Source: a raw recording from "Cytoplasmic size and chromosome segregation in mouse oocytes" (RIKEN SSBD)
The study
The authors artificially decrease or enlarge the cytoplasm of mouse oocytes, film controls alongside, and examine the spindle, which forms without centrosomes, and chromosome behaviour in meiosis I.

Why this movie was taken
It is one of many recordings made to compare oocytes of different cytoplasmic size. Whether this oocyte was halved, doubled or a control was not recorded, nor was its stage at the first frame. Left panel: confocal fluorescence, a maximum projection of 11 planes 4 µm apart, so depth is lost. The archive names no markers: green (EGFP channel) is probably spindle microtubules and magenta (mCherry channel) probably chromosomes, both inferred. Right panel: transmitted light, middle plane only. There are 162 frames, about 5.17 min apart, from 0 to 832 min; 41 are missing and black. The field is 53 µm wide, 0.119 µm per pixel as recorded, and may not hold the whole cell. Jumps of the whole field are probably the microscope re-centring. Images are smoothed, with gamma 0.8 and one fixed contrast per channel, so a weak channel can show mostly background; bleaching is uncorrected. The recording was not chosen for what it shows and may be uneventful.

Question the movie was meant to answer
How do the spindle and chromosomes behave over time in this oocyte, and does that depend on cytoplasmic size?

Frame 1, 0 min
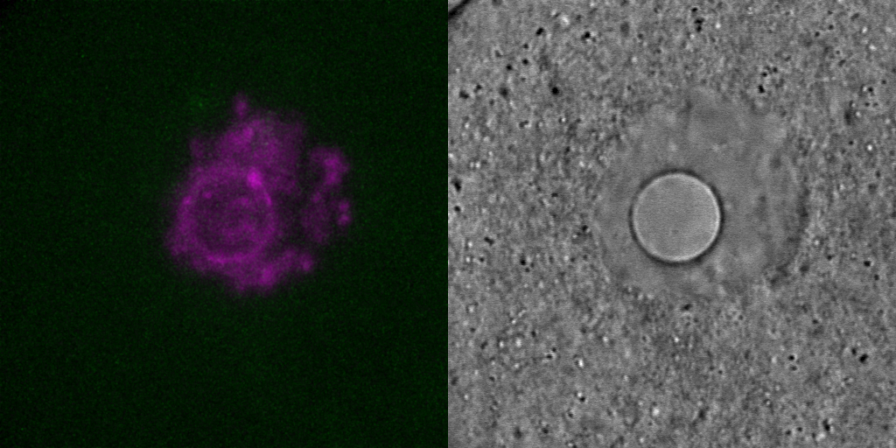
This is a mouse oocyte still in prophase I arrest, or at most on the verge of leaving it: its nucleus, the germinal vesicle, is intact. In transmitted light the nucleus is a smooth zone about 24 µm across that excludes the granules of the surrounding cytoplasm, and it holds one large, sharply bounded nucleolus about 10 µm wide. The probable chromosome marker outlines that nucleolus and continues into irregular clumps through the nucleoplasm. Such a perinucleolar ring is known from fully grown, transcriptionally quiet oocytes competent to resume meiosis, although some chromatin here still lies away from it. Individual bivalents cannot be resolved.

The probable microtubule channel is faint and diffuse, with no spindle or clear asters, as expected before nuclear breakdown.

Normally, when cAMP falls, CDK1–cyclin B activates, the nuclear envelope breaks down and the chromosomes condense. Many acentriolar organizing centres and chromatin-driven nucleation then build a microtubule ball that becomes bipolar, aligns the bivalents and migrates to the cortex for polar body extrusion. The experiment asks whether cytoplasmic volume, by setting the supply and dilution of spindle and checkpoint components, alters that assembly and the fidelity of segregation. This oocyte's size class is unknown, and the field does not show its full outline.

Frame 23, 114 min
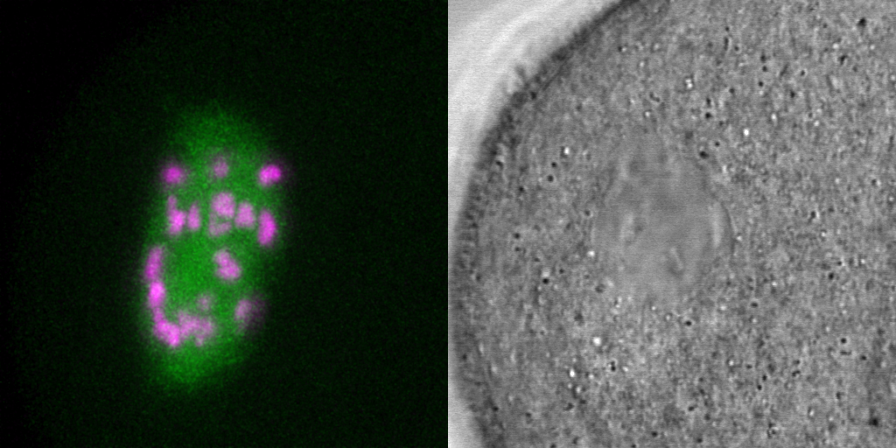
The oocyte has left prophase arrest and entered prometaphase I. The germinal vesicle and nucleolus were still intact at 67 min, with only faint microtubule patches near the nucleus, probably organizing centres; both had gone by 83 min. CDK1–cyclin B activation presumably drove this, along with the condensation that turned perinucleolar chromatin into compact bodies.

Those bodies first sat crowded together, with microtubules among them and brightest at two opposite ends by 93 min. By 114 min microtubules have accumulated strongly into an elongated mass roughly 33 µm long and 12 µm wide, probably by chromatin-driven nucleation plus growth from organizing centres, with motors such as kinesin-5 pushing antiparallel microtubules apart, as known in mouse oocytes (PMC12457643). The mass excludes granules in transmitted light. Its ends are broad and diffuse, so bipolarity is likely but pole focusing is incomplete.

The bivalents have spread along the mass, several at its edges, and are not congressed. Elongation within about 30–50 min of nuclear breakdown looks early compared with the hours often reported, but this cannot be tied to cytoplasmic size.

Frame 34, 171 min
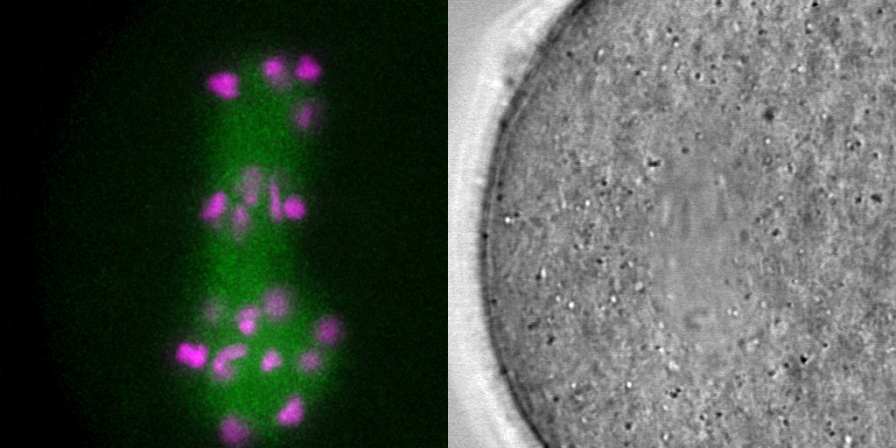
The spindle has overshot in length before gathering its chromosomes, and is already starting to draw back. Bipolar sliding stretches the microtubule mass from about 36 µm at 119 min to about 50 µm at 150–155 min, longer than the roughly 25–35 µm usual for mouse meiosis I, and narrows its middle to about 10 µm. By 171 min it spans about 46 µm, although straightening of its bent end or tilt in depth could contribute.

The bivalents have been carried apart into three groups: about four at one end, five in a row across the shaft and ten scattered through the broad opposite end. This is not anaphase. The roughly 19 bodies fit 20 intact bivalents, with unequal groups and some left between. The middle five have tightened into a row since 150 min, several stretched along the axis as if pulled from both poles, so local congression has probably begun.

Outward motor forces, probably kinesin-5, may have outrun kinetochore attachment, which stabilizes over hours in mouse oocytes. Both ends remain blunt. Whether large cytoplasm, imaging stress or reporter expression contributes cannot be told.

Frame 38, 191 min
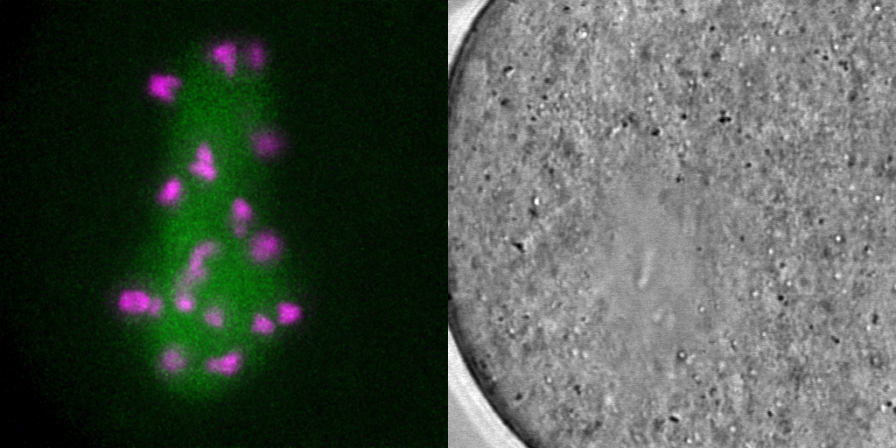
The spindle keeps drawing in after its overshoot, and its scattered bivalents are mixing again along its length rather than settling into a plate. The span between the outermost bivalents falls from about 43 to 36 µm, mostly by 181–186 min, and the microtubule mass from about 46 to 41 µm, while the narrow shaft fills out into a pear shape. Poleward transport or depolymerization at the microtubule ends, with crosslinking motors such as HSET or dynein, may now outweigh outward sliding, although tilt in depth could shorten the projection too.

The gaps between the three groups have largely closed. The middle row has loosened into a skewed string, so the congression I proposed was transient. One body near the narrow end appears to have moved inward, but its track is ambiguous at 181–191 min. A rod about 5 µm long, also visible in transmitted light, is probably a bivalent stretched along the axis, suggesting opposing pulls on some homologues. Bivalents still lie at both ends and edges, consistent with unstable prometaphase attachments.

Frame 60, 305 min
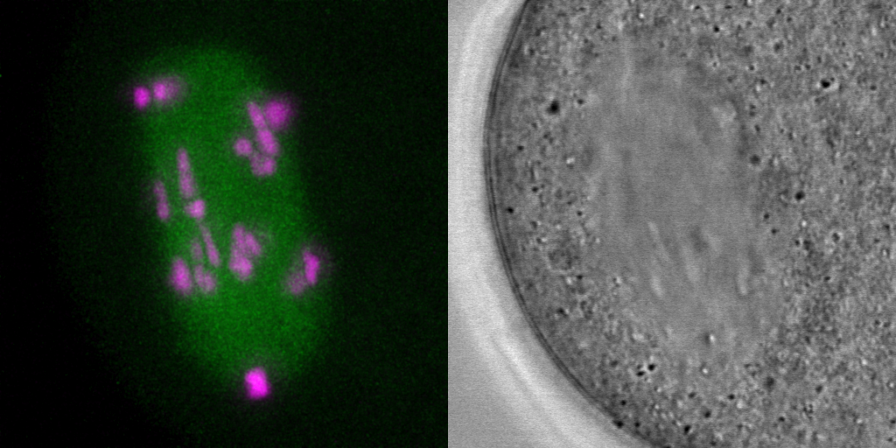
The spindle has shrunk much further and then re-extended into a thick barrel, and its bivalents now come under tension, but no metaphase plate has formed. The probable microtubule signal falls from about 41 µm long at 191 min to a stubby 30 × 17 µm mass at 238 min, with bivalents scattered through it. It lengthens again to about 41 µm by 263 min and then holds roughly 41 × 16 µm. The contraction I described was therefore temporary. Its axis swings by about 35° and back meanwhile, so tilt may exaggerate the shortening, but the broadening suggests that microtubule bundles slid together before outward sliding, probably by kinesin-5, won again.

Many bivalents, mostly compact at 212 min, have become rods up to about 6 µm long, aligned with the axis and also visible in transmitted light. Kinetochore fibres are probably pulling homologues toward opposite poles while chiasmata hold them together. This is not anaphase.

Between 284 and 305 min several bivalents draw into a loose band past mid-spindle, but a cluster remains nearer one end, two lie by that pole and one beyond the other. These outliers are probably not bioriented. Their unattached or erroneous kinetochores could sustain checkpoint signalling, though rare misaligned bivalents are known to have little effect on mouse meiosis I (PMC3898714).

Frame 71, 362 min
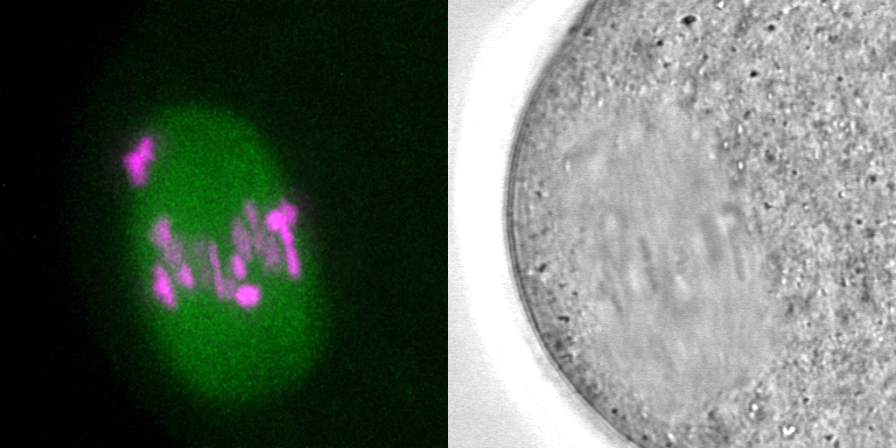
The oocyte has now congressed most of its bivalents, reaching an incomplete metaphase I-like state. Bivalents spread along much of the spindle at 305 min now form a ragged plate about 12 µm deep. Many are axis-aligned rods, as expected if homologues are pulled toward opposite poles, while cohesion still holds them together. A probable single bivalent from the far pole moves inward slowly until about 341 min, then faster, joining the plate's edge. Kinetochore motors such as CENP-E, or polar ejection forces, may drive this.

The pair at the other pole stays outside the microtubule mass, merging into one outline but not congressing. A faint body near that pole at 341 min is gone by 362 min, so its identity is unclear.

The spindle shortens from roughly 42 to 36 µm and broadens, perhaps as poleward pulling and microtubule-end disassembly offset sliding. It also nears the cortex side-on, its gap shrinking from about 13 to 8 µm; actin-driven migration is likely, though drift in depth could contribute.

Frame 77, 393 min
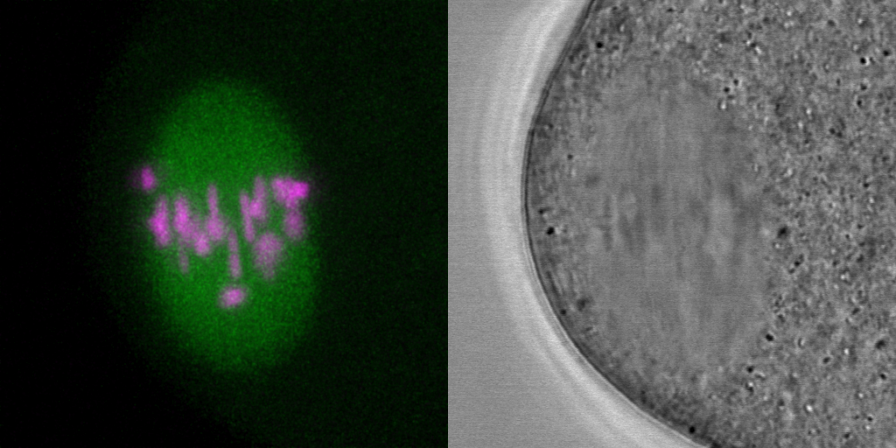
The oocyte is still in an unsettled prometaphase/metaphase I-like state, trading outliers rather than completing its plate. The pair stranded beside one pole separates: both bodies are present at 367 min but only one at 377 min. The other may have joined the plate, though its path is unseen. The remaining body holds its place until 388 min, then moves about 4 µm toward the plate by 393 min, hugging the spindle's edge. This contradicts my earlier suggestion that the pair was not congressing. A late capture by spindle microtubules, followed by kinetochore-motor transport, probably explains the abrupt start.

Meanwhile, a compact bivalent at the plate's opposite edge slips poleward by about 3–4 µm before 382 min and stays there, probably through unbalanced attachment. The others remain largely axis-aligned rods in a ragged band about 12 µm deep, without anaphase separation.

The spindle stays about 35 µm long and roughly 8–9 µm from the cortex, so shortening and cortical approach have paused.

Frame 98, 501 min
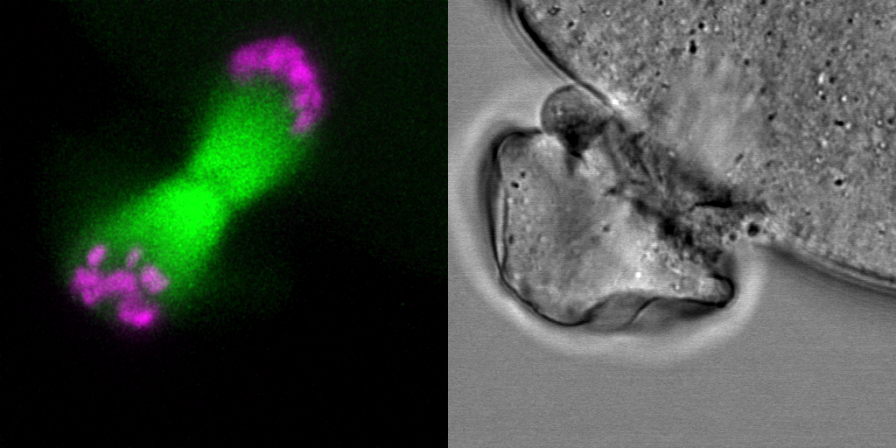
The oocyte has gone through anaphase I and is extruding its first polar body. The spindle first shortens from about 34 to 31 µm, mostly near 440–450 min, and its gap to the cortex narrows from about 8 to 6 µm or less. Its bivalents never form a tight plate: at 475 min they still span about 18 µm, two lie toward one pole, and a bright one that has crept along the flank since about 408 min sits outside the spindle, about 8 µm off the equator. Separation begins between 475 and 491 min with this misalignment unresolved, unless it was corrected within those minutes. Mouse meiosis I is known to be little affected by rare misaligned bivalents (PMC3898714). APC/C activation presumably released separase, which cleaved arm cohesin.

At 491 min the oocyte is in anaphase: parallel microtubule bundles fill a barrel about 20 µm wide between two sets some 28 µm apart, with a few bodies trailing by up to about 7 µm on one flank. The spindle has also rotated, probably pulled by cortical forces, from side-on to crossing the bulging polar body's base. A small round lobe buds beside it.

By 501 min the sets lie about 32 µm apart with no laggard between them, though crowding prevents a check of equal segregation. The microtubules are denser and pinched to roughly 6 µm where the cortex constricts, probably by actomyosin acting on a bundled midzone. They still span the neck, so abscission looks incomplete.

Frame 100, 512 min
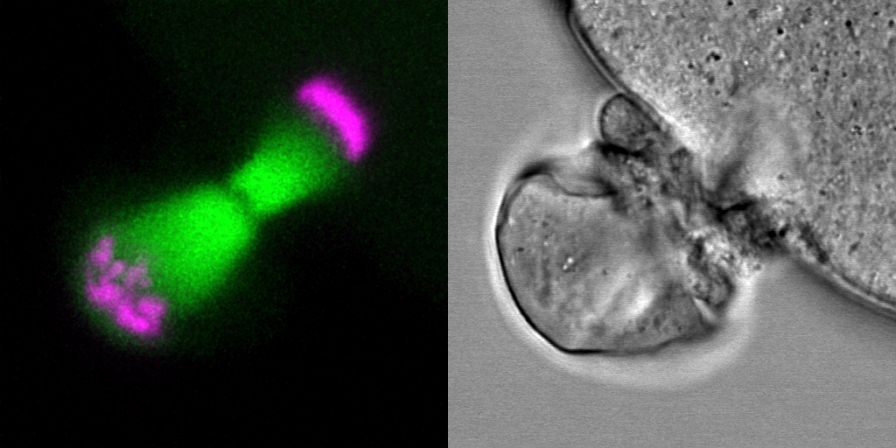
The oocyte is in late anaphase/telophase I: its spindle is becoming a midbody-like bridge while the two chromosome sets reorganize separately. The sets stay about 32 µm apart, so spindle elongation has paused.

A dim band already faint at the neck sharpens by 506–512 min, with dense microtubules on either side. In other dividing cells, tightly packed midzone proteins can mask or exclude tubulin there, so this need not mean severing. The neck remains roughly 5 µm wide, and abscission looks incomplete. The oocyte half-spindle narrows and its signal retreats from the chromosomes toward the midzone, probably as polar microtubules disassemble while PRC1-type bundles persist. The polar-body half stays broader.

The oocyte's crescent of chromosomes flattens into a compact plate about 10 µm long, probably through clustering, though turning edge-on could contribute. The polar-body set remains lumpier. The polar body itself, folded at 501–506 min, rounds up by 512 min, suggesting its cortical tension is still changing.

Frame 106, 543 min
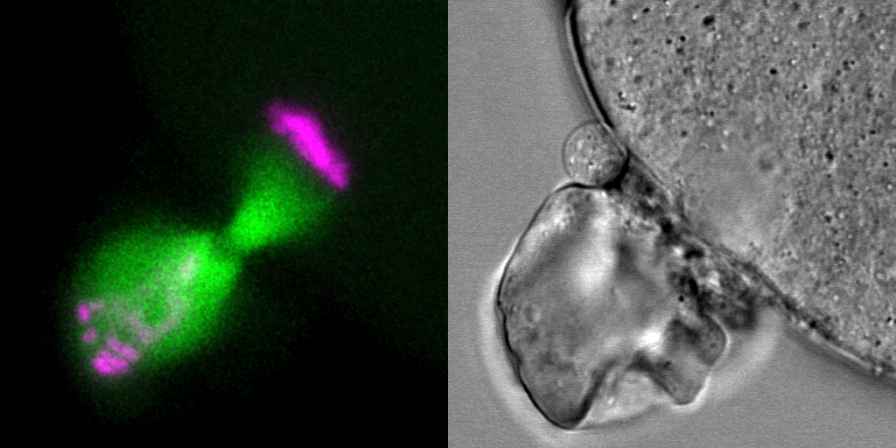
The two chromosome sets now behave differently, although they still share one midzone. The oocyte keeps its chromosomes in a compact plate, lengthened slightly to about 12 µm and about 15 µm from the neck. They stay condensed, as expected because meiosis II follows without an interphase, but no new spindle is visible around them. The oocyte half-spindle persists as a cone widening from the neck, fainter near the chromosomes.

In the polar body, the cluster loosens from about 517 min. By 532 min weaker chromosome signal extends through the microtubule mass, to within about 5 µm of the neck, leaving a few bright bodies at the far end. Losing polar anchorage while the cortex deforms probably scatters them, though rotation of a ring-like set could look similar in projection.

Changing folds and blebs suggest persistent actomyosin contraction, so the earlier rounding was transient. The neck narrows to about 3–4 µm, but microtubules still flank its dim band; abscission remains unproven.

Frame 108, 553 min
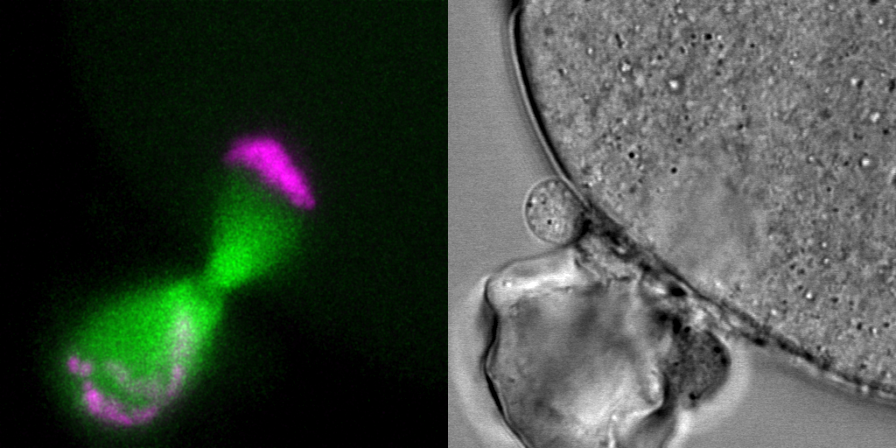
The two chromosome sets are rearranging further while the midzone still links oocyte and polar body. In the oocyte, the straight plate of 543 min bends into a thicker crescent, about 12 µm across and concave toward the midzone. It stays condensed and about 15 µm from the neck, so it is probably reshaping, or turning in depth, without being pulled either way. The half-spindle cone persists below it, and no meiosis II spindle is visible around it.

In the polar body, the chromosome signal now traces an arc around the far end of the microtubule mass, with a weaker limb along one side to within about 5 µm of the neck. This favours a tilted or opened ring or cup over the scattering I proposed, though projection hides its true shape.

The neck stays roughly 4 µm wide and its dim band is less distinct, so there is no evidence of abscission. The polar body's folds and lobes keep changing, consistent with continuing cortical contraction.

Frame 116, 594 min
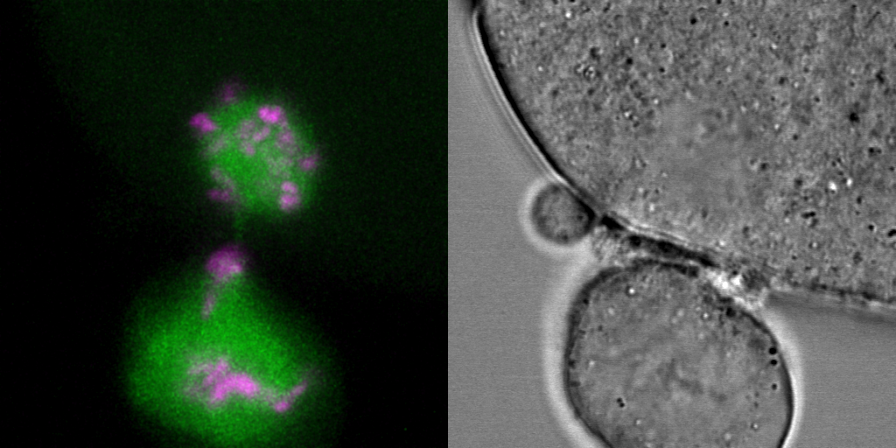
The oocyte is entering prometaphase II directly, without rebuilding a nucleus: it dismantles the midzone and assembles a new microtubule ball around its chromosomes. The compact crescent turns ragged by 568 min and breaks into clumps by 579 min. By 589 min separate bodies surround a mass about 14 µm across, which has no clear poles yet. Rising cyclin B–CDK1 and RanGTP-driven nucleation on chromatin probably drive this. Crowding prevents counting, so segregation cannot be checked.

The midzone cone fades mostly between 568 and 589 min, leaving a faint thread to the polar body. The link is therefore nearly gone, though abscission is unproven.

The polar body rounds into a smooth oval about 27 µm wide, so its contractions have eased, and its microtubule signal spreads throughout without spindle order. One chromosome group, probably from the side limb, reaches the division site by 579 min and stays there with a trailing strand, perhaps drawn along bridge microtubules. This weakens the single ring or cup I favoured.

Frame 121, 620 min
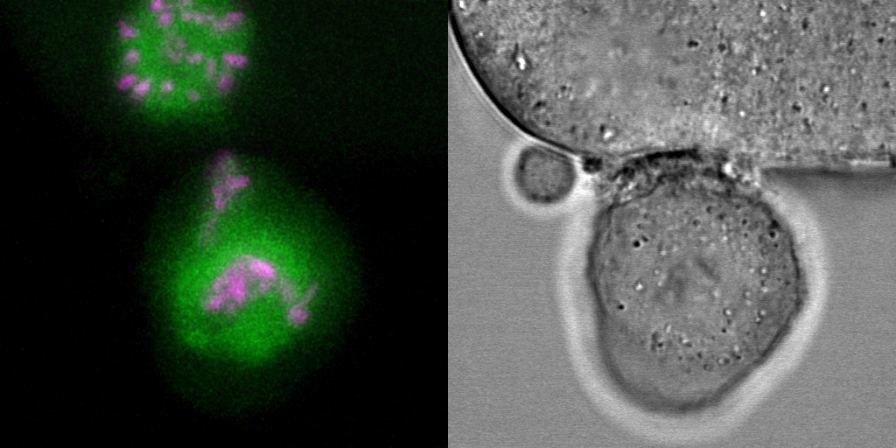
The oocyte remains in prometaphase II: microtubules keep supporting a ball, now about 15–16 µm across, without establishing poles. Its chromosomes spread apart around the edge, many as short rods pointing outward. This resembles the early belt known in meiosis I, where kinesins push chromosome arms toward a spindle's surface. Roughly 17–20 bodies can be distinguished, close to the 20 dyads expected, but overlap prevents a segregation check. The ball stays about 12 µm from the cortex; its sideways shift mostly follows the oocyte turning relative to the polar body.

The midzone thread dwindles to a very faint stub, still just detectable below the ball at 610–615 min and lost by 620 min, although abscission itself cannot be seen.

In the polar body, microtubule signal draws inward around the main chromosome group, which folds into an arch by 610 min. Chromatin-driven nucleation may be restarting, without bipolar order. A smooth, granule-poor bulge forms at its far end. The other chromosome group loosens but stays at the division site, trailing about 10 µm, so bridge microtubules alone probably do not hold it there.

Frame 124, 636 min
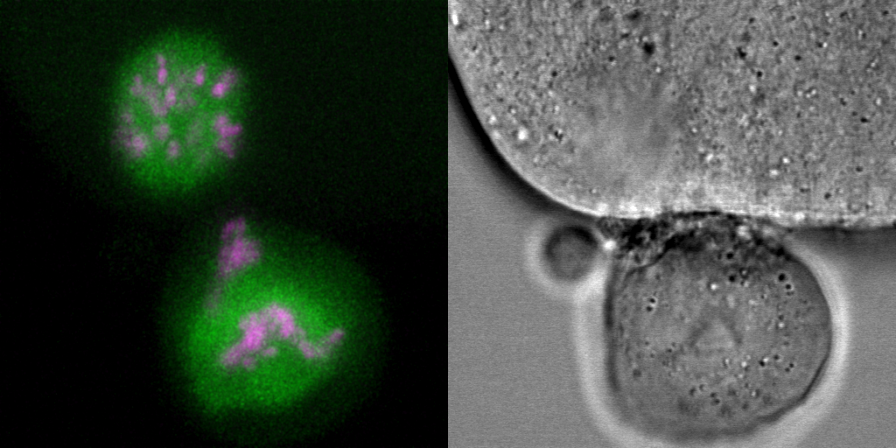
The oocyte's meiosis II spindle is probably starting to become bipolar. Its microtubule ball elongates toward the division site, from about 16–18 µm across at 630 min to an oval roughly 20 × 15 µm at 636 min. Microtubules now extend beyond the chromosomes at both ends, more so toward the polar body. Several chromosomes that pointed outward as rods now lie closer to the long axis, and more appear inside the outline. Kinesin-5 sliding is probably sorting microtubules into two opposing sets while kinetochores begin attaching. Neither end is focused and no plate has formed; rotation in depth could add to the elongation.

The polar body draws in its far-end bulge and shortens from about 31 to 27 µm, suggesting cortical tension is evening out. Its main chromosome arch opens into a zigzag about 13 µm across over a small, smooth, granule-poor patch, still within diffuse microtubules without poles. The group at the division site has not moved away.

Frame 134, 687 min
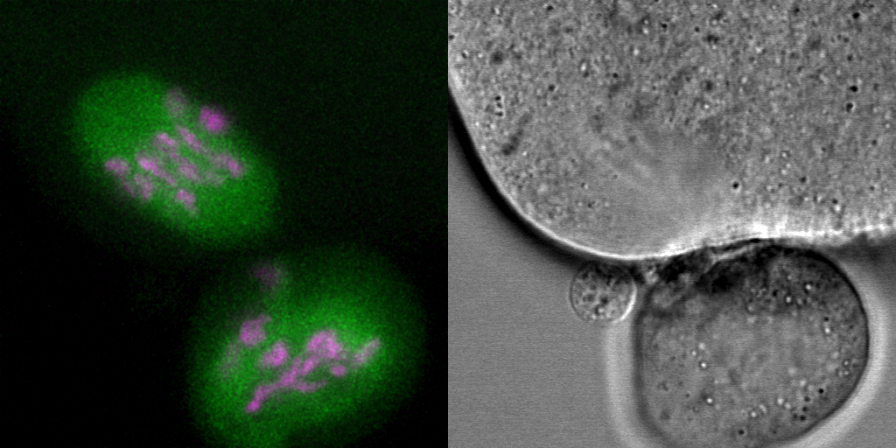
The oocyte's meiosis II spindle has become bipolar, confirming the tentative start at 636 min. Its oval lengthens steadily to about 27 µm by 672 min and then nearly stops, while staying about 15 µm wide, as expected if antiparallel sliding is now balanced by inward forces. Both ends remain blunt. The axis swings from roughly perpendicular to oblique relative to the cortex, with one end close to it.

Chromosomes scattered through the oval gather into a loose mid-spindle band about 11 µm deep, many as parallel rods along the axis. Sister kinetochores are probably biorienting. One bright and one faint body remain at the spindle's edge, so this is not yet a settled metaphase II plate.

In the polar body, the division-site group splits: a compact body moves several micrometres toward the main group, leaving a faint remnant near the neck, so that group was not permanently anchored. The main arch flattens into an irregular bar about 17 µm long, suggesting weak microtubule forces, though no spindle poles form.

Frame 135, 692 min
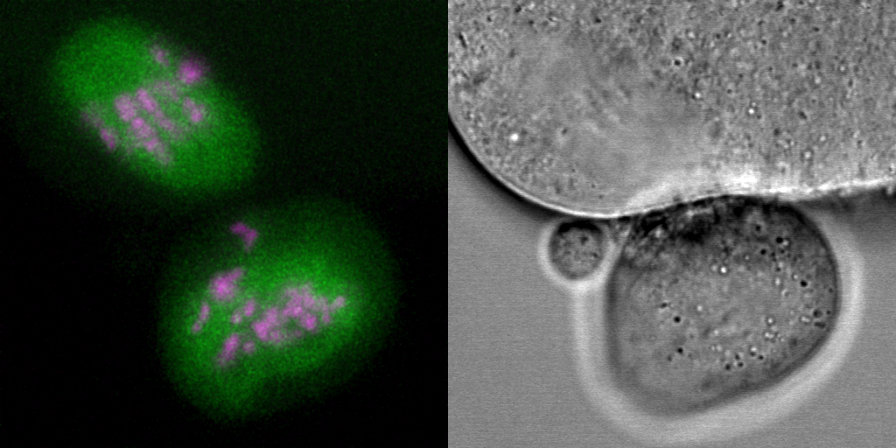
The oocyte's meiosis II spindle is holding a steady bipolar state while its chromosomes probably continue to sort. It stays about 27–28 µm long and oblique, with one blunt end within a few micrometres of the cortex, so opposing sliding and inward forces are probably balanced. Its mid-spindle chromosome band looks shallower, about 8–9 µm along the axis against about 11 µm five minutes earlier, with many rods still parallel to the axis. Opposing kinetochore pulls could be drawing it in, but a shift in sampled depth could also hide or blur some bodies. The two edge bodies have not congressed, so this is not yet a settled metaphase II plate, and no sisters have separated.

In the polar body, the bar I described now appears as a cluster of many small bodies, suggesting condensed individual chromosomes rather than a nucleus re-forming. The faint remnant near the neck also appears brighter and compact. The changed focus of granules supports a depth shift, which could explain both changes. Microtubules around them stay diffuse, without poles.

